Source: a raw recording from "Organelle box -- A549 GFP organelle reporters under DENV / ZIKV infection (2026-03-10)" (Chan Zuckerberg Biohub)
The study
Live A549 human lung adenocarcinoma cells, each well carrying one GFP-tagged organelle marker, were imaged in 3D every 6 h on a spinning-disk confocal. There were four conditions: two uninfected replicate wells, Dengue virus and Zika virus. With this marker, 32 uninfected, 8 Dengue and 16 Zika fields were filmed.

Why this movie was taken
It is one uninfected control field (well A1) of this collection, a reference for the infected wells; it was not chosen for what it shows. Left: GFP-tagged NPM1, a nucleolus marker, as a maximum projection that may not span the whole cell depth, reduced in size, shown with gamma 0.7 and fixed contrast; the brightest parts can saturate. Right: label-free phase reconstructed from brightfield, one plane only. Scale 0.353 µm per pixel. There are only 4 frames, at 0, 6, 12 and 18 h after the first frame, so cells can move, divide or detach unseen between them. There is no added correction for bleaching, drift or focus. Fields of one well may overlap and are not independent replicates.

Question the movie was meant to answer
Without virus, what do the NPM1 signal and the cells' number, shape and arrangement look like over 18 h, and does anything change?

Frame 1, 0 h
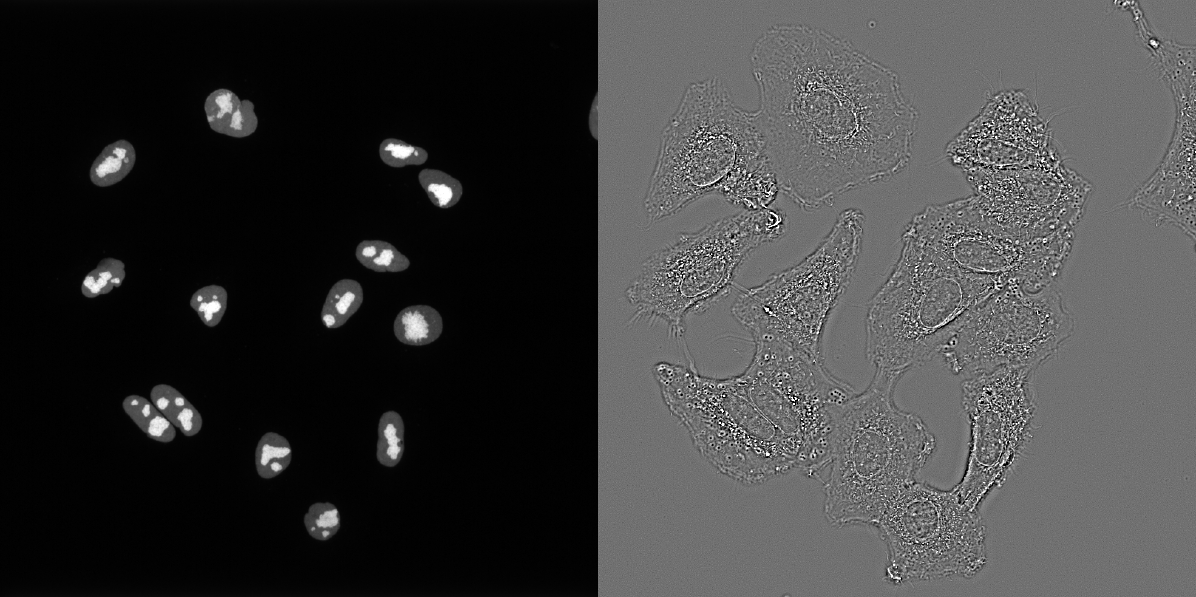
These A549 cells are making ribosomes, and GFP-tagged NPM1 marks where. In other work, NPM1 forms much of the nucleolus's outer granular component, a liquid-like condensate around sites of rRNA transcription and processing where ribosomal subunits assemble. It exchanges constantly with the nucleoplasm, so both nucleolar shape and the nucleoplasmic pool respond to rRNA output, stress and cell cycle. Flaviviruses replicate in the cytoplasm, but some of their proteins enter the nucleus; this uninfected well shows what nucleoli and cells do without them.

About 14 nuclei lie wholly in the field, with another cut by its edge. All appear to be in interphase: NPM1 is concentrated in one to several irregular nucleoli per nucleus, with a weaker nucleoplasmic pool and almost none in the cytoplasm. The lobed, often joined outlines suggest fused nucleoli that are probably active. One rounded nucleus holds a single large, ragged nucleolus, perhaps normal variation or an early step toward mitosis. The nucleus of the broadest cell is lobed, or is two overlapping nuclei, and two nuclei lie side by side lower in the group, possibly sisters.

The cells are flat and attached, with granular cytoplasm and thin retraction fibres, forming loose, touching islands with open substrate to spread and divide into.

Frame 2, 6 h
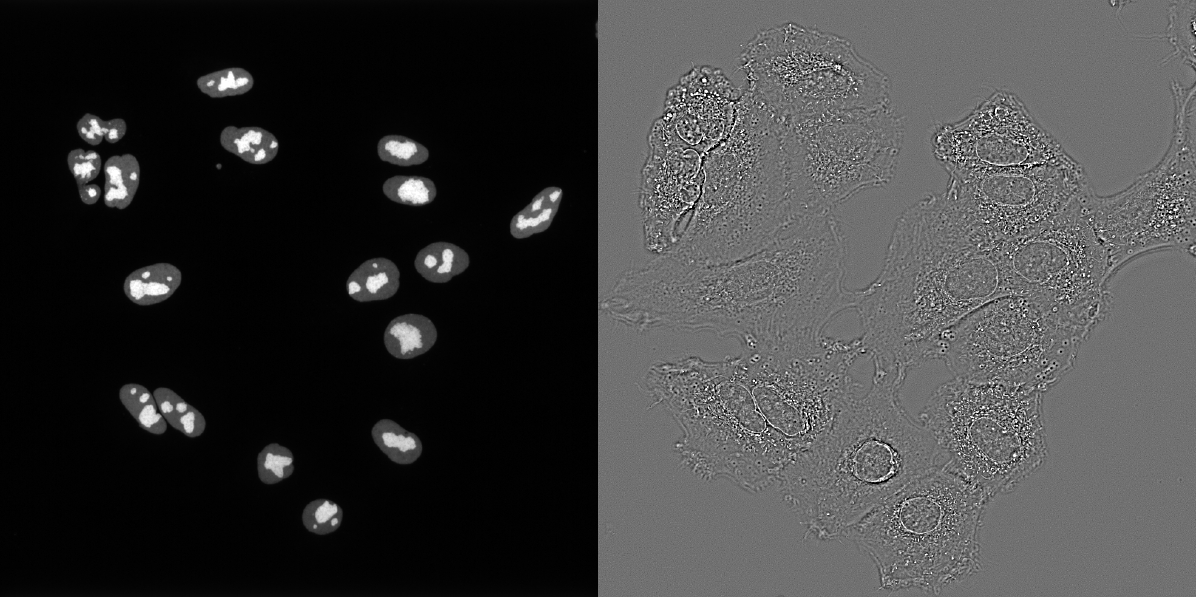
The population is probably growing by division while interphase nucleoli stay intact. About 17 nuclei now lie wholly in the field, up from about 14. One increase is probably the right-hand cell, which has pulled inward and joined the island. The other two are in the upper-left group, which has gone from four nuclei to six. Two smaller cells, each with its own nucleus, now share the ground of the single broad cell. That cell probably divided, or split if its lobed nucleus was really two. The second gain is a compact pair beside them, likely sisters. The gap hides both events, and immigration is possible.

The compact pair has deeply lobed nuclei, one split into unequal parts. Mis-segregated chromosomes or mechanical squeezing could cause this. A tiny NPM1-positive body, perhaps a micronucleus, lies nearest one of the broad cell's successors, about 40 µm from the lobed pair, so the two oddities need not share a cause.

NPM1 is still packed into irregular nucleoli with a dimmer nucleoplasmic pool, so nothing suggests widespread nucleolar stress. Several nuclei look broader, from cell-cycle growth or flattening. The rounded nucleus has enlarged and keeps its single large nucleolus, so it was not already entering mitosis at 0 h. The lower close pair persists: sisters or one binucleate cell.

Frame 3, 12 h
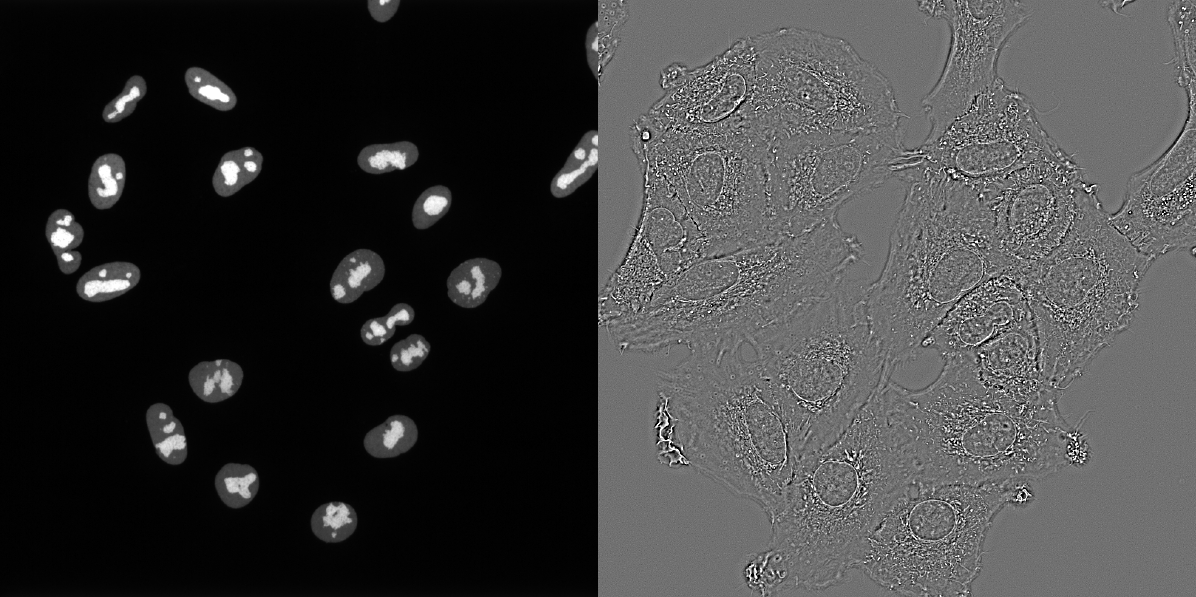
The culture keeps dividing and migrating, while NPM1 stays in irregular nucleoli with a dimmer nucleoplasmic pool. In the right-hand island, two compact cells with small nuclei now lie side by side where the rounded nucleus was. They are probably recent daughters of an unseen mitosis, whose nucleoli have already re-formed. The rounded nucleus is the likely parent: it is the only one missing, because each other nucleus of the island has a plausible successor close by, several with a recognisable nucleolar pattern. The daughters, at about 130–145 µm², are well below its 6 h size of about 220 µm². One of them is dumbbell-shaped.

Whole nuclei still number about 17, because this gain offsets the right-hand cell moving partly out; another cell is entering at the top. The lower close pair has separated into two spread cells, arguing against one binucleate cell. Upper left, one lobed nucleus persists in unequal parts; the other has probably become elongated as its cell spread, favouring reversible shape change there. The possible micronucleus is no longer visible.

Granular clumps without visible NPM1 now sit at several cell margins, perhaps shed or retracting cytoplasm.

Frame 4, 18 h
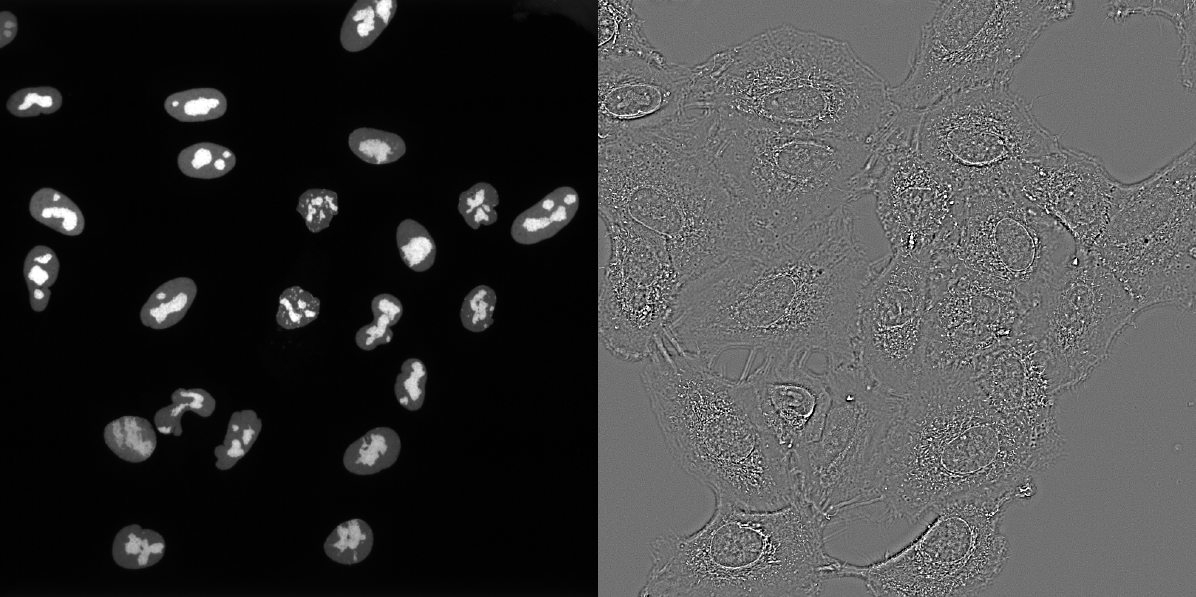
Division is now the main change, and it has caught NPM1 rebuilding nucleoli. Whole nuclei rise from 17 to about 21: three gains probably reflect unseen mitoses, and the fourth is the right-hand cell returning. In the central gap, two small, crinkled nuclei hold many NPM1 specks among larger patches, where one nucleus with two nucleoli sat at 12 h. These are probably early G1 sisters collecting NPM1 into prenucleolar bodies. One sister also has a faint cytoplasmic NPM1 haze and several cytoplasmic specks, as expected of nucleolus-derived foci, which keep NPM1 into G1 in other work [PMC3347620]. That makes nucleolar stress less likely.

Another compact pair has replaced the broad right-hand nucleus. Lower left, two nuclei have become three, two of them irregular and one sharply bent. Lobing thus recurs in probable new daughters, while the earlier dumbbell persists with its nucleolus spanning the neck.

Beside them, a rounded nucleus in a flat cell has pale, banded nucleoli only about twice as bright as its nucleoplasm, against about four times in most others. Its NPM1 is spread more evenly, perhaps before mitosis, though similar nuclei in another uninfected field stay that way for 12 h.

A flat cell cut by the upper right corner has NPM1 throughout its visible cytoplasm. Its nucleus is out of view, so recent mitosis and abnormal localisation both remain possible. Elsewhere nucleoli remain compact and the islands have largely joined, without general nucleolar loss.

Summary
NPM1 concentrates in the nucleolus's granular component, where other work places ribosome-subunit assembly, and keeps a dimmer nucleoplasmic pool. In these uninfected A549 cells, most nuclei held one to several compact, irregular nucleoli at every time point, typically about four times brighter than the nucleoplasm. At 0 h, about 14 whole nuclei lay in loose islands. By 6 h there were about 17: the right-hand cell had moved in, and the upper-left group had gained two, probably because the broad cell and one other divided. By 12 h the total was unchanged, because a probable new pair replacing the rounded nucleus offset the right-hand cell's partial exit. By 18 h there were about 21, with three more probable divisions, and the islands had largely joined. Two small nuclei then carried many NPM1 specks beside larger patches, probably sisters rebuilding nucleoli after an unseen mitosis. Division, migration and spreading thus rearranged the culture while nucleolar organisation was kept or rebuilt. No mitotic figure was caught, so parentage is inferred.

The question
Partly answered. In all four frames most NPM1 sits in interphase nucleoli, with no field-wide dispersal. The clear cytoplasmic exceptions come at 18 h: faint haze and specks in one speckled sister, and diffuse signal in a cell cut by the upper right corner. Cells stay flat and attached, rise from about 14 to 21 whole nuclei, and close most gaps between islands. About six unseen divisions plus the right-hand cell's entry would account for the rise. Median nuclear area grows from about 155 to 200 µm². Nucleoli in the lower field pale by 18 h, but their nuclei are broader, their summed projected signal is kept or higher, and upper-left nucleoli do not fade. Flattening or local focus therefore fits better than NPM1 loss or uniform bleaching. The 6 h interval hides mitoses and any brief deaths. One field describes an uninfected reference, not the well's variability or a virus comparison.

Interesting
1. The speckled pair at 18 h may show early G1 sisters rebuilding nucleoli in step. Cytoplasmic NPM1 specks in one sister resemble nucleolus-derived foci, which keep NPM1 into G1 [PMC3347620], so I am fairly confident; stress confined to two cells is an alternative. Imaging every 5 min with a DNA dye and fibrillarin would show parentage and assembly order.

2. Lobed or bent nuclei recur in probable new daughters (6, 12 and 18 h). A micronucleus-sized NPM1-positive body appears only at 6 h, away from the lobed pair. Segregation errors or mechanical squeezing could explain the lobing. One nucleus stayed lobed while another probably recovered. The pattern is moderately sure, its cause unsure. Histone and lamin reporters, followed through mitosis, would separate these.

3. The banded nucleus at 18 h differs from its pale neighbours: their nucleoli remain about four times brighter than the nucleoplasm, whereas its own are only about twice as bright and its nucleoplasmic pool is higher. NPM1 is probably redistributed there, which focus alone would not explain. Approach to mitosis is possible but unsure, because another uninfected field has a similar nucleus that lasts 12 h without dividing. Full-depth stacks with a cell-cycle reporter would test it.

